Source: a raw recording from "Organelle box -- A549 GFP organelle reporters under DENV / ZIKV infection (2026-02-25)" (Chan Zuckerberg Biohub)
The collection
Live A549 human lung adenocarcinoma cells, each well carrying one GFP-tagged organelle marker, were imaged every 6 hours under four conditions: two uninfected replicate wells, Dengue-virus-infected and Zika-virus-infected. With this marker there are 17 uninfected, 9 Dengue and 9 Zika fields. Fields of one well may overlap and are not independent replicates.

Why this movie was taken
It is one field of uninfected control well A4, for comparison with the infected wells; it was not chosen for any event. Left panel: GFP-tagged ATP1B3, a plasma membrane marker, as a maximum projection that may not span the cells' whole depth, shown with gamma 0.7 and fixed contrast; the brightest parts can saturate. Right panel: label-free phase of the same field, one plane, reconstructed from brightfield. Spinning-disk confocal, 0.352 µm per pixel. There are only 4 frames, at 0, 6, 12 and 18 h after the first frame, so cells can move, divide or detach unseen between frames. No correction for bleaching, drift or focus was added.

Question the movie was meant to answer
Without virus, how do the cells, their arrangement and the ATP1B3 signal look at each time point, and what, if anything, changes over 18 h?

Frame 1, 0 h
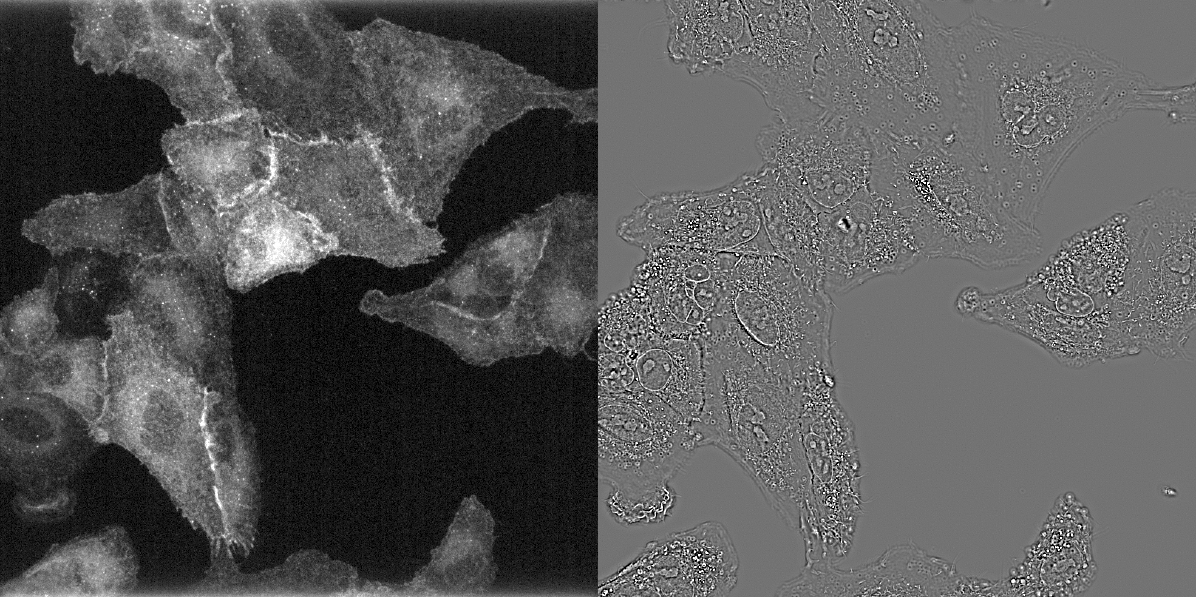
These A549 lung adenocarcinoma cells are making and maintaining a surface whose Na⁺/K⁺-ATPase carries the GFP-tagged β3 subunit, ATP1B3. From other work, the β subunit helps the catalytic α subunit fold, leave the ER and reach the plasma membrane, where the pump exports three Na⁺ for two K⁺ per ATP, sustaining the ion gradients behind membrane potential, cell volume and coupled transport. This uninfected well shows how much shape, contacts and marker distribution shift over 18 h without virus, the baseline for the Dengue and Zika wells.

At the start the cells form loose, subconfluent islands with open substrate between them. They are flat and well spread, some drawn into tapered ends, and phase shows intact nuclei with nucleoli amid granular cytoplasm. ATP1B3 covers the cell surfaces as a fine haze and is strongest along many cell–cell borders, while most free edges are weaker. Two apposed membranes, seen partly edge-on, could explain this without selective recruitment to contacts. Scattered puncta are probably endosomes or secretory carriers, though the marker alone cannot identify them. Marker level differs severalfold between neighbours, one compact cell being brightest, which may reflect expression or cell thickness. No cell is clearly rounded for mitosis or blebbing.

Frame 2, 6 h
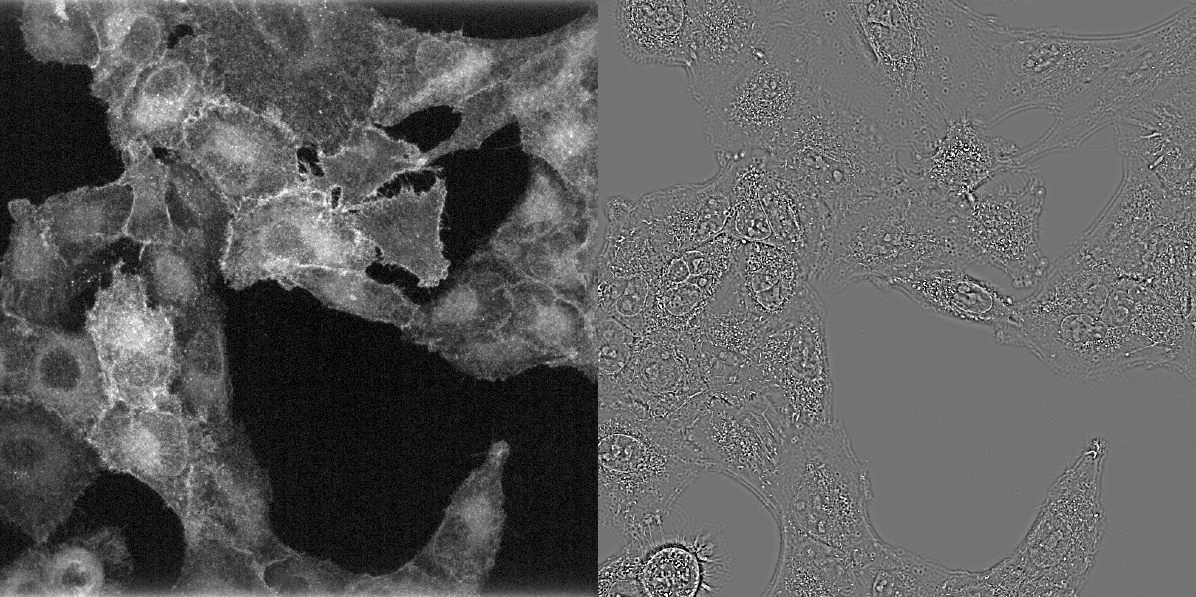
The uninfected cells are migrating and remodelling their contacts, merging the separate islands into a more continuous sheet, and cover rises from about 60 to 70% of the field. The right-hand island now meets the central group, and the lower cells, which the left-hand column had reached only at its tip, join it broadly, although a large open area remains. Spreading, migration, arrivals from outside the field and unseen divisions could all contribute, and 6 h sampling cannot separate them.

In the centre, neighbours have also pulled apart. Small gaps, some crossed by thin ATP1B3-positive strands, lie where cells still formed a continuous layer at 0 h, so most strands are probably retraction fibres or remaining adhesions. The bright margins of these gaps could carry marker left from recent contacts. However, one central cell's serrated outer margin, already facing open substrate at 0 h, has brightened too, while smooth margins of the large open area are dim, so folded or edge-on membrane probably contributes.

At the lower left, one cell has rounded up with fibres radiating to the substrate, consistent with mitotic rounding. No chromosomes are visible, and rounding after partial loss of adhesion leaves similar fibres [PMC10165398]. ATP1B3 stays at surfaces and borders, with a stronger central haze in several cells and faint nuclear rims not evident at 0 h. The rims suggest an ER pool beyond simple thickness, although focus could contribute.

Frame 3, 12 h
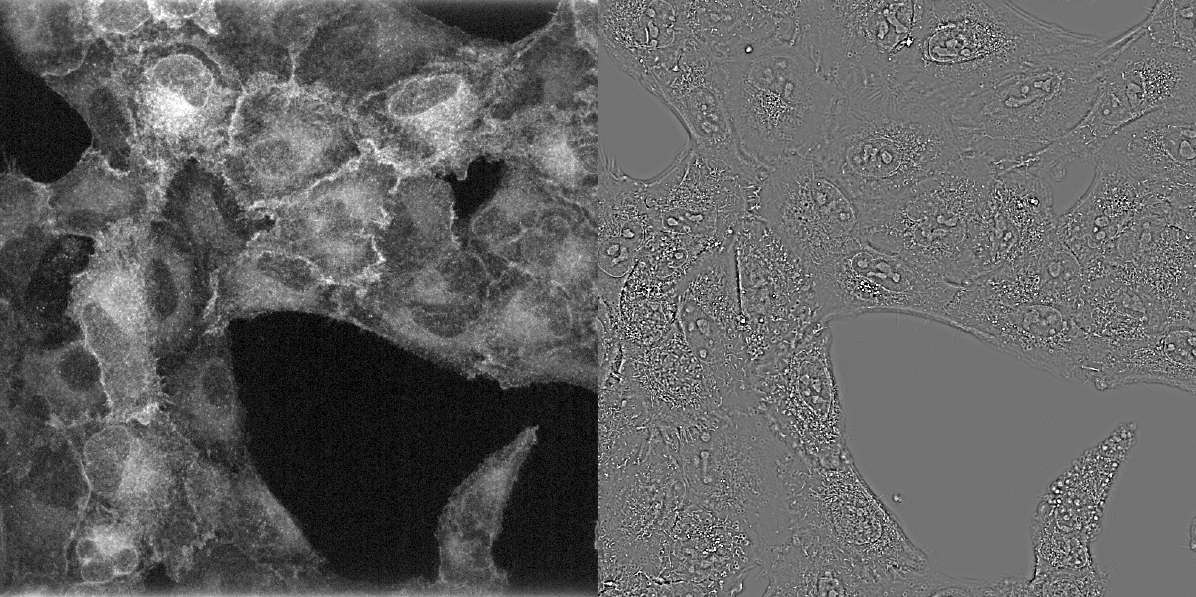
The uninfected cells are closing the sheet, which now covers about 79% of the field. Neighbours have spread into most of the small central gaps and the lower-left opening, leaving one reduced gap toward the right, and the upper-left opening has about halved. After the earlier separation in the centre, protrusion and spreading now prevail, though division may have contributed. The rounded lower-left cell is no longer seen. A compact cell nearby holds three ATP1B3-rimmed profiles, roughly 7–11 µm across, that look like nuclear lobes or separate nuclei. An abnormal mitosis followed by respreading could leave such a cell, but large vacuoles, an unrelated cell or detachment of the rounded one cannot be excluded.

The large open area persists, having lost only about a tenth of its size. Its upper border is smooth and concave, probably under actomyosin tension; in other epithelia, concave edges favour purse-string movement and convex ones crawling [PMC12527913]. The tapered cell has pushed its tip about 14 µm further and narrowed, stays attached at its base to cells below, and looks more vesicle-rich in phase.

ATP1B3 still marks jagged, interdigitating borders, while most smooth free edges are weaker, as expected if membrane folding and overlap set much of the brightness. Several cells show haze beside the nucleus and clearer nuclear rims, strengthening the case for an additional ER–Golgi pool. The bright left-column cell has elongated but still outshines its neighbours, suggesting stable expression differences.

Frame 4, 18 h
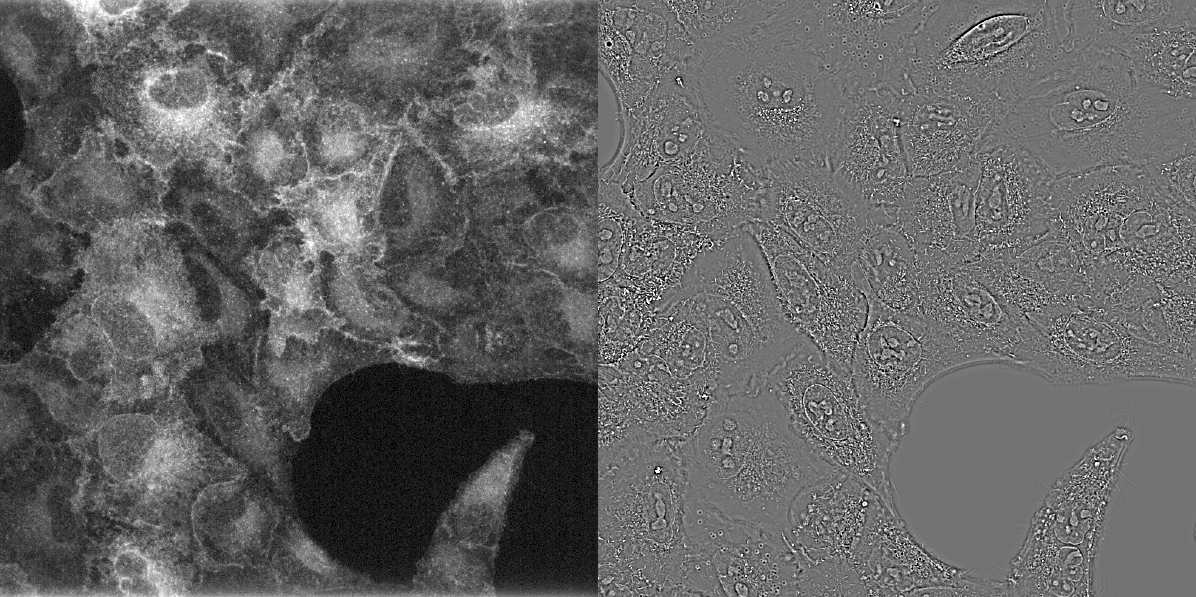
The uninfected cells are close to completing the sheet, which now covers about 86% of the field. They have closed the right-hand and top openings and nearly filled the upper-left one. The large open area has lost over a quarter of its size, mainly because cells have advanced by 20–30 µm into its upper-left corner, while its upper margin further right has barely moved. Closure is therefore local, probably driven by crawling and spreading, with the remaining smooth, concave edge consistent with tension. Cell number matters too: roughly two dozen nuclei at 0 h have become nearly forty, a larger rise than that in covered area. Divisions or arrivals, not just spreading of resident cells, therefore probably supplied much of the new cover.

The tapered cell keeps its tip in place, and its broader base now shows a second nucleus behind an ATP1B3-marked border, so another cell, possibly a sister, lies against it. Neighbours have rearranged so much that many 12 h borders cannot be matched. Two compact cells side by side near the centre could be sisters from an unseen division, or simply crowded neighbours.

ATP1B3 still outlines contacts, but somewhat less continuously, with new bright folds near the open edge and persistent perinuclear haze and nuclear rims. The probable bright left-column cell has spread and dimmed somewhat, yet still exceeds the cells on either side, so thickness and lasting expression differences could both contribute. No widespread rounding or blebbing appears, so this baseline includes substantial marker redistribution alongside cell movement.

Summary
Uninfected A549 cells keep ATP1B3, a β subunit of the Na⁺/K⁺-ATPase, on a surface they continually reshape. From other work, β subunits help the α subunit mature and reach the membrane, and only assembled α–β complexes leave the ER [PMC8192048]. The movie shows marker location, not pump activity.

At 0 h, flat cells form loose islands, with ATP1B3 as a surface haze, scattered puncta and bright lines at many contacts. By 6 h the islands have joined, small new gaps crossed by membrane strands have opened where central cells had touched, and one lower-left cell has rounded. By 12 h most central gaps and the lower-left opening are filled and the rounded cell is no longer seen; a compact cell nearby has three rimmed, nucleus-like profiles. By 18 h the sheet is nearly continuous except for one reduced opening beside a still tapered cell and a sliver at the upper left. Nuclei rise from roughly two dozen to nearly forty, so divisions or arrivals probably supply much of the new cover, alongside crawling and spreading. Nuclear rims of ATP1B3 appear by 6 h, while contact lines become somewhat more broken by 18 h.

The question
The movie answers partly. It clearly shows that, without virus, subconfluent islands cover about 60% of the field at 0 h and merge into a sheet covering about 70, 79 and 86% at 6, 12 and 18 h, without widespread rounding or blebbing. ATP1B3 marks surfaces and borders in every frame, and its average brightness over cells changes little. Its distribution changes, with long contact lines and puncta at 0 h, jagged borders at 6 and 12 h, and patchier borders with perinuclear haze at 18 h. The brightest puncta become roughly half as dense by 6 h, a fall also seen to differing degrees in three other uninfected fields from both wells. Crowding, cell thickness or focus could explain some of this, so these changes need not mean altered expression or trafficking. Six-hour gaps prevent reliable tracking and counting of divisions or losses, and one field cannot establish what is typical. Infected wells should be compared at matched time and density.

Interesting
1. ATP1B3 rims around nuclei are not evident at 0 h but appear in several cells by 6 h, as bright puncta decline and before the sheet fills. Strong perinuclear patches also become more numerous, but so do cells. Rims suggest subunit in the ER and nuclear envelope, perhaps newly made; a focus change could mimic this. The appearance is fairly certain, its cause is not. Co-image ER and Golgi markers, label surface protein separately, and take full z-stacks.

2. At 6 h, margins of newly opened gaps and one serrated edge that already faced open substrate are bright, whereas smooth edges of the large opening are dim. Membrane folding may therefore set much of the border signal, but marker left from former contacts could explain the gap margins. Confidence is moderate. Compare ATP1B3 with a lipid-anchored membrane reporter in full z-stacks.

3. The large opening closes unevenly: between 12 and 18 h its upper-left corner fills while its upper margin further right barely moves. Local protrusion may be opposed by actomyosin tension along the concave edge. The uneven closure is clear; the mechanism is a guess. Image actin and myosin every few minutes, with a nuclear label to count divisions, and use laser cuts or myosin and Rac inhibition.

